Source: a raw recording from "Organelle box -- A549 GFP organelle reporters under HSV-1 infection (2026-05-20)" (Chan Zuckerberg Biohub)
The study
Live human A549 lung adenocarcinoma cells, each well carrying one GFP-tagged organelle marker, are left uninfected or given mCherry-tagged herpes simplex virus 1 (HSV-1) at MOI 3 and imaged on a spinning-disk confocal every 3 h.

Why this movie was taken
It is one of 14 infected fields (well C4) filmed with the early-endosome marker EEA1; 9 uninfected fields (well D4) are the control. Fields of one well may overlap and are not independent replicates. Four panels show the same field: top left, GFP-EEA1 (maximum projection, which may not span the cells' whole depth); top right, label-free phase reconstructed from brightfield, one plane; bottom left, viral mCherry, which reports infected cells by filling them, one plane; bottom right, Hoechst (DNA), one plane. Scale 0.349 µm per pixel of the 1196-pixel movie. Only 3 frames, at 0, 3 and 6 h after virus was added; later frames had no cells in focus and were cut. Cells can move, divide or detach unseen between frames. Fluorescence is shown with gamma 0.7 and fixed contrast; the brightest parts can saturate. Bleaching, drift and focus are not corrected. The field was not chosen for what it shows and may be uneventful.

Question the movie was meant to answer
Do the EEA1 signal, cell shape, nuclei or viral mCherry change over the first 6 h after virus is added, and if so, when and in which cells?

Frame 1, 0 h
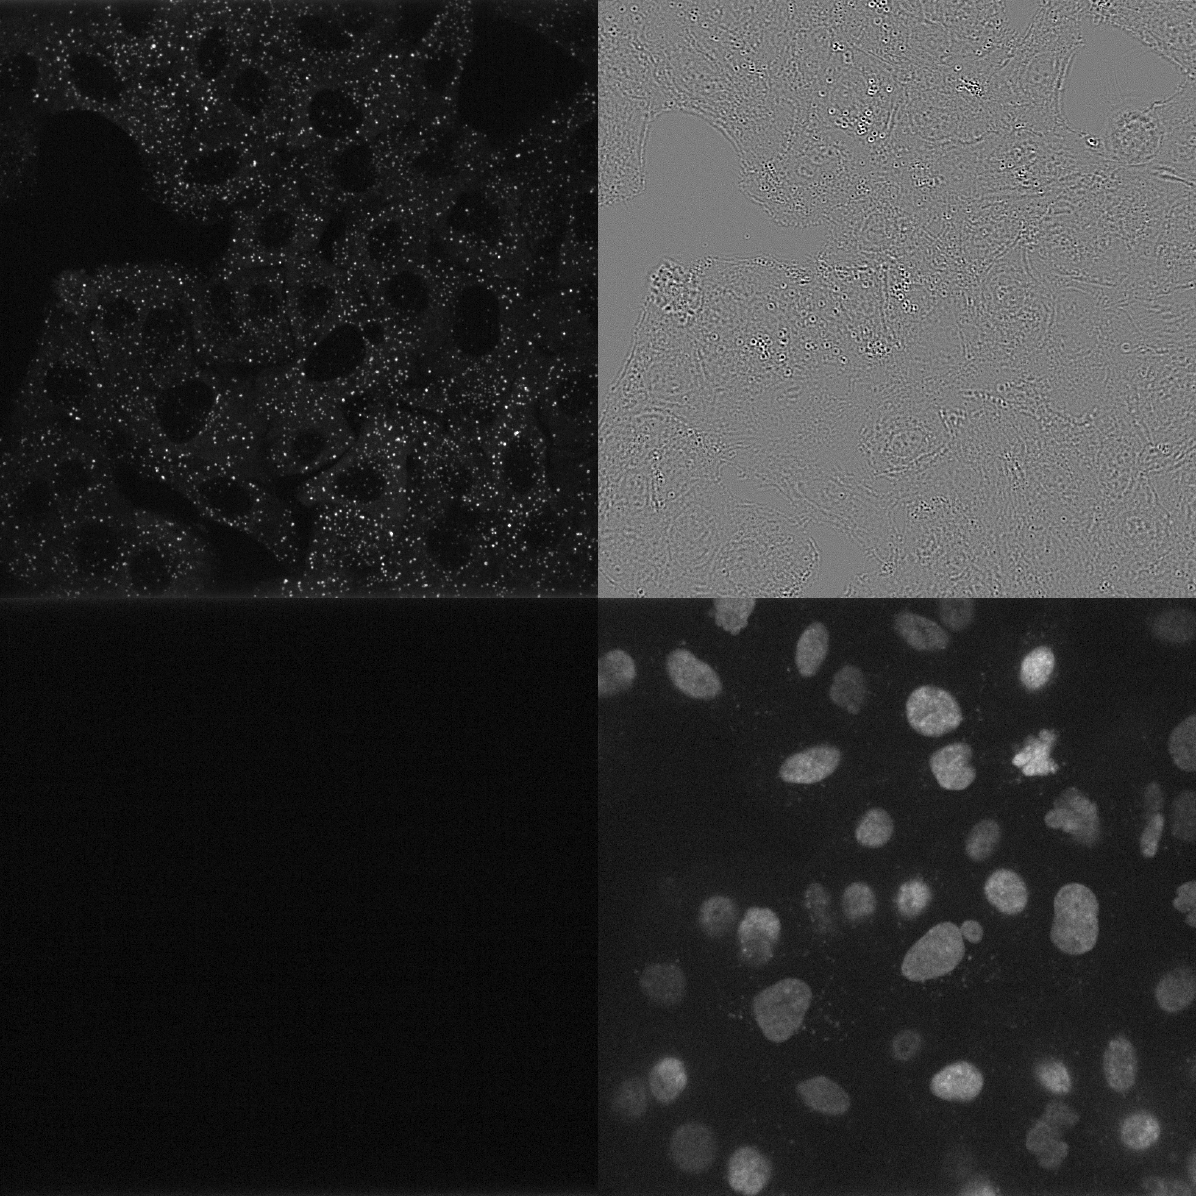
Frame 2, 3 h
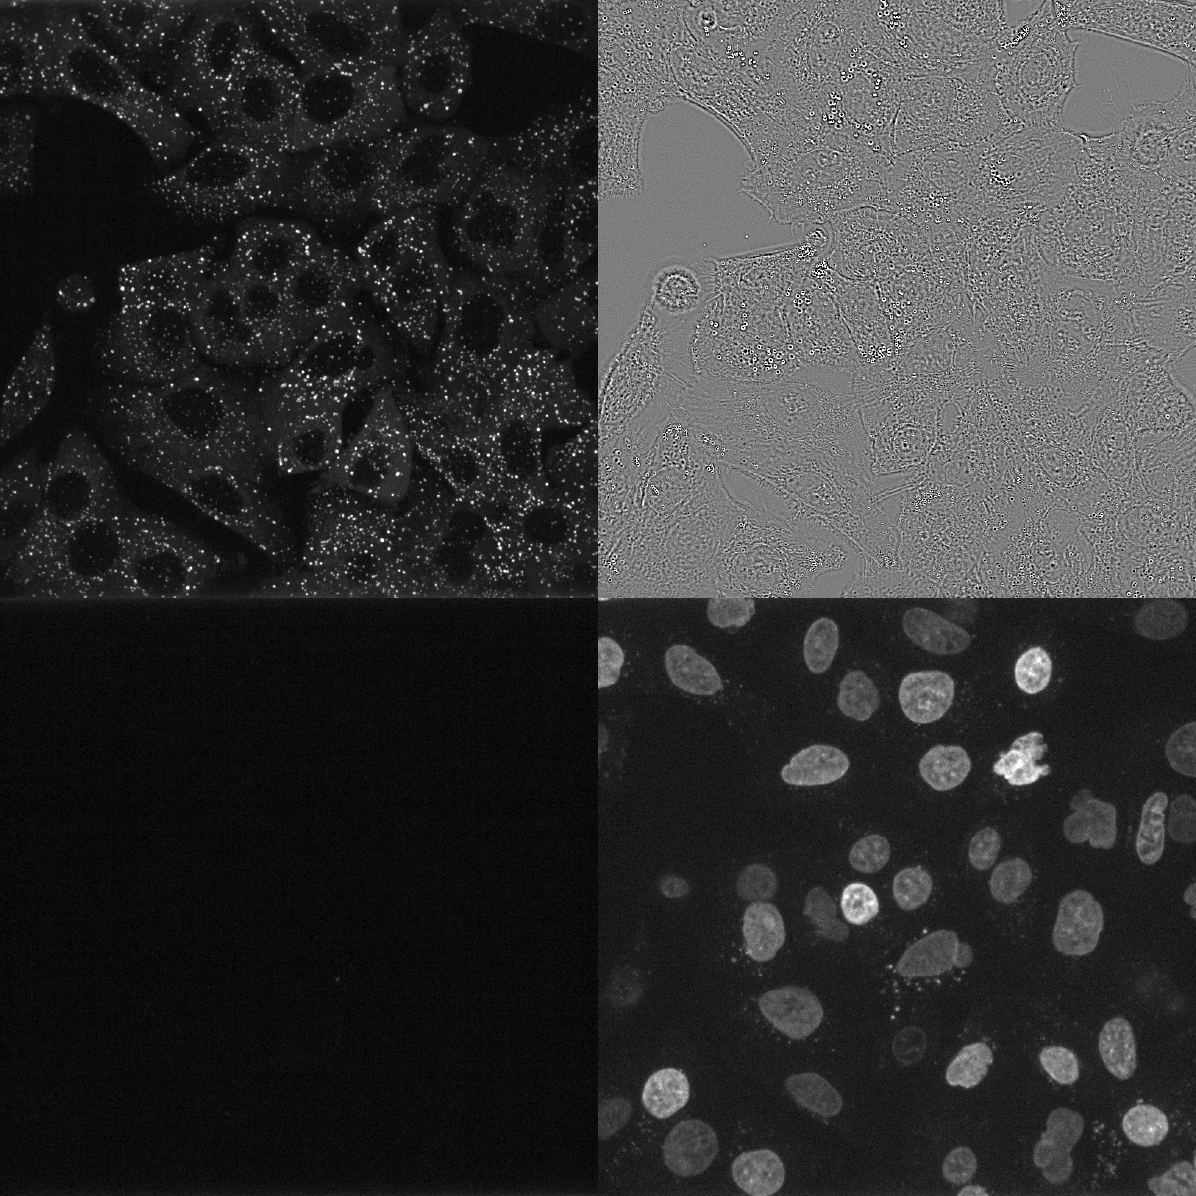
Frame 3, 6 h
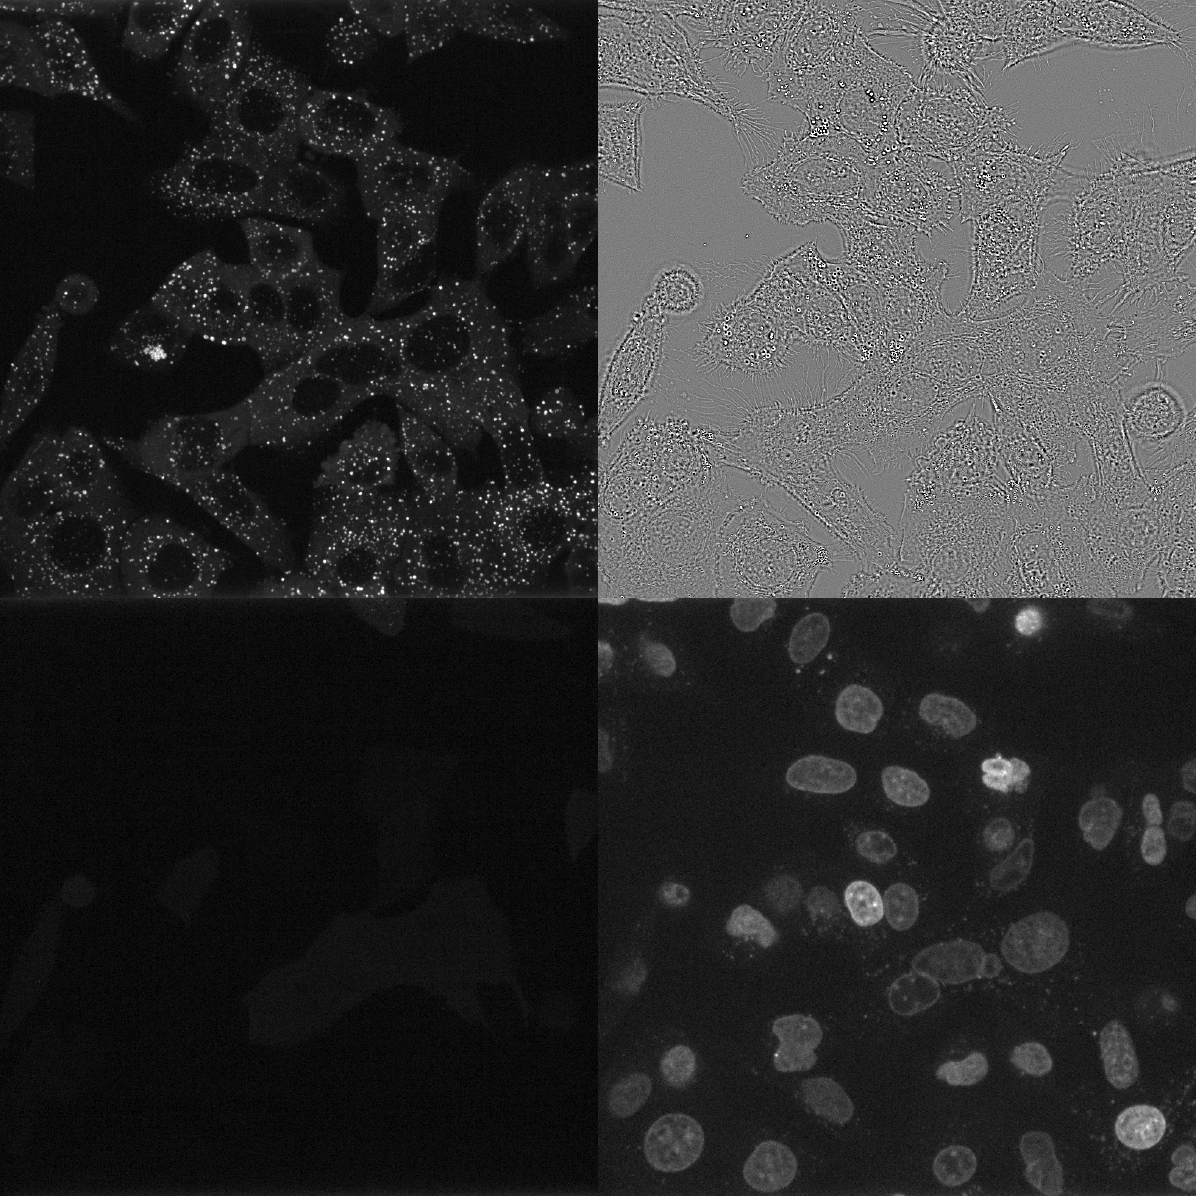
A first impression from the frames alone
Positive cells lose the borders between them while the rest of the sheet separates: candidate syncytium. Frames: at 3 h the compact cell carrying trace mCherry is outlined by dark clefts in the GFP-EEA1 panel. By 6 h those clefts are gone, and three nuclei lie close together in one area of nearly uniform mCherry. Over the same hours most other cells part from each other, so this group changes in the opposite direction. Inference: cytoplasmic fusion explains both the lost clefts and the uniform reporter better than simple crowding. Against it, the compact cell may have re-spread onto its neighbours, and separately infected cells can match in brightness. Fusion within 6 h would be early for most HSV-1 strains.

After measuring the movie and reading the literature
Three infected cells may have merged by six hours
In one group of three neighbouring lung cells, between 3 and 6 hours after herpes virus was added, a gap closed, the nuclei drew together and the viral red protein became nearly even across all three, which fits cell fusion but does not prove it.

First, what could not be tested: there is no membrane label, no photobleaching and no frame between 3 and 6 h, so fusion here is an inference from a single group of three cells.

Herpes simplex virus carries a fusion machinery, yet most strains do not merge their host cells unless a viral mutation or drug releases the brake. At 3 h only one compact cell, A, carries a trace of viral mCherry, which stops short of its neighbour B. B and a large-nucleus cell, C, are separated by a cleft almost as dark as empty substrate. At 6 h the cleft is gone and the three nuclei sit in one mCherry-positive area whose territories agree within 4% of net signal, with no step at the B-C boundary. An injected 10% step is recovered there. The nuclei have drawn together, A-B from 31 to 19 µm and B-C from 52 to 26 µm. The first report needs one correction: A and B had no dark cleft at 3 h, so that pair may already have been joined.

Would separate cells look like this? Usually not: in three other infected fields 26 of 31 contacting nuclear pairs differ by more than 10%, median 97%, and a step at one contact lasts from 6 to 21 h. But 5 of 31 match within 4%. Some may be binucleate cells, split nuclei or fusions, which I cannot tell apart, so a match alone is not proof. Other results also go against: the B and C nuclei differ by 8-10%, positive cells in this field vary less than elsewhere, and gaps close in uninfected sheets too. Convergence of the size measured at B-C was not seen by the automatic linker in any of six movies, but it did not recover B-C itself, so rarity is not shown.

The GFP panel is a maximum projection and could hide a cleft beneath an overlapping cell. The mCherry and Hoechst panels are single planes, not averaged over time, and show none of the holes that overlapped negative cells leave in C_4_14.

I put fusion at 55%; matched separate cells and an A-B pair joined earlier are the main rivals. One further case, in 1 of 3 infected movies, is only suggestive. Whether the virus's glycoproteins caused it is untested.

The record has no paper and does not name the strain. The nearest work opened, PMC5962101, shows drug-released fusion by wild-type HSV-1 in Vero cells, possible only before cells round up. What would be new is an undrugged case at 3-6 h in A549 cells, watched live, and that rests on one event.

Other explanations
(a) Separate cells pressed together with similar infection levels, ~22%: 5 of 31 other contacting pairs match, signal is faint, gaps close in controls too. Against: three must match, A was ahead at 3 h, no step at B|C.
(b) A and B already one binucleate or connected cell at 3 h, with C fusing or matching later, ~14%: no dark cleft lay between them. Against: the faint mCherry stops at A.
(c) A large infected cell spread over or under neighbours, ~6%: the GFP is a maximum projection, so an overlapping sheet could hide the cleft. Against: mCherry and Hoechst are single planes, and overlapped negative cells in C_4_14 show as dark holes; none here.
(d) Wrong nuclear identity over the 3 h gap, ~3%: B keeps its small lobe; C is the nearest large nucleus.
(e) Imaging artefact, under 2%: mCherry is unsaturated, does not copy GFP, and negative cells stay at background.

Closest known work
Nearest: PMC5962101 (opened by passages). Wild-type HSV-1 in Vero cells forms syncytia (3 or more nuclei) with salubrinal; drug added up to 4 h gives full fusion, at 6 h half, at 8-10 h none because cells have rounded. Same: HSV-1, up to MOI 3, fusion possible only before rounding. Differs: drug-released, Vero, read at 12-18 h, no live reporter. What would be new: one undrugged, live, 3-6 h case in A549, if real.
PMC10675736 (opened by passages): strain HB94 fuses cells strongly with gathered nuclei, HN19 only a little; Vero, 24 h, MOI 0.01, fixed.
PMC13556964 (opened by passages): review of syncytium-forming HSV-1.
PMC5676043 (opened by passages): live single-cell HSV-1 in H1299; variability between cells; no fusion passage returned.
PMC1779275, PMC3003269, PMC10892784 (abstracts only): fusion from without or hyperfusogenic strain ANG.

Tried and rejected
C_4_15 elongated pair: step shrinks after 6 h but a boundary remains to 21 h; not counted. C_4_14 arm: a nucleus from a cluster separated by a GFP-dark gap at 3 h later tracks the large cell (27 against 43 at 6 h, so unequal then; 146/157 at 9 h; 287/307; 452/497; 874/838 at 21 h), but cells overlap there and identity is unsure. First pair table used quantised medians (B-C difference 20%) and split nuclei; replaced by means, which still miss nucleus A. My first draft's claim that a chance match is 'well below a few percent' was an unsupported estimate and is withdrawn after a check. C_4_6 at 9 h is black. Searches for HSV fusion onset in A549 gave no direct match.

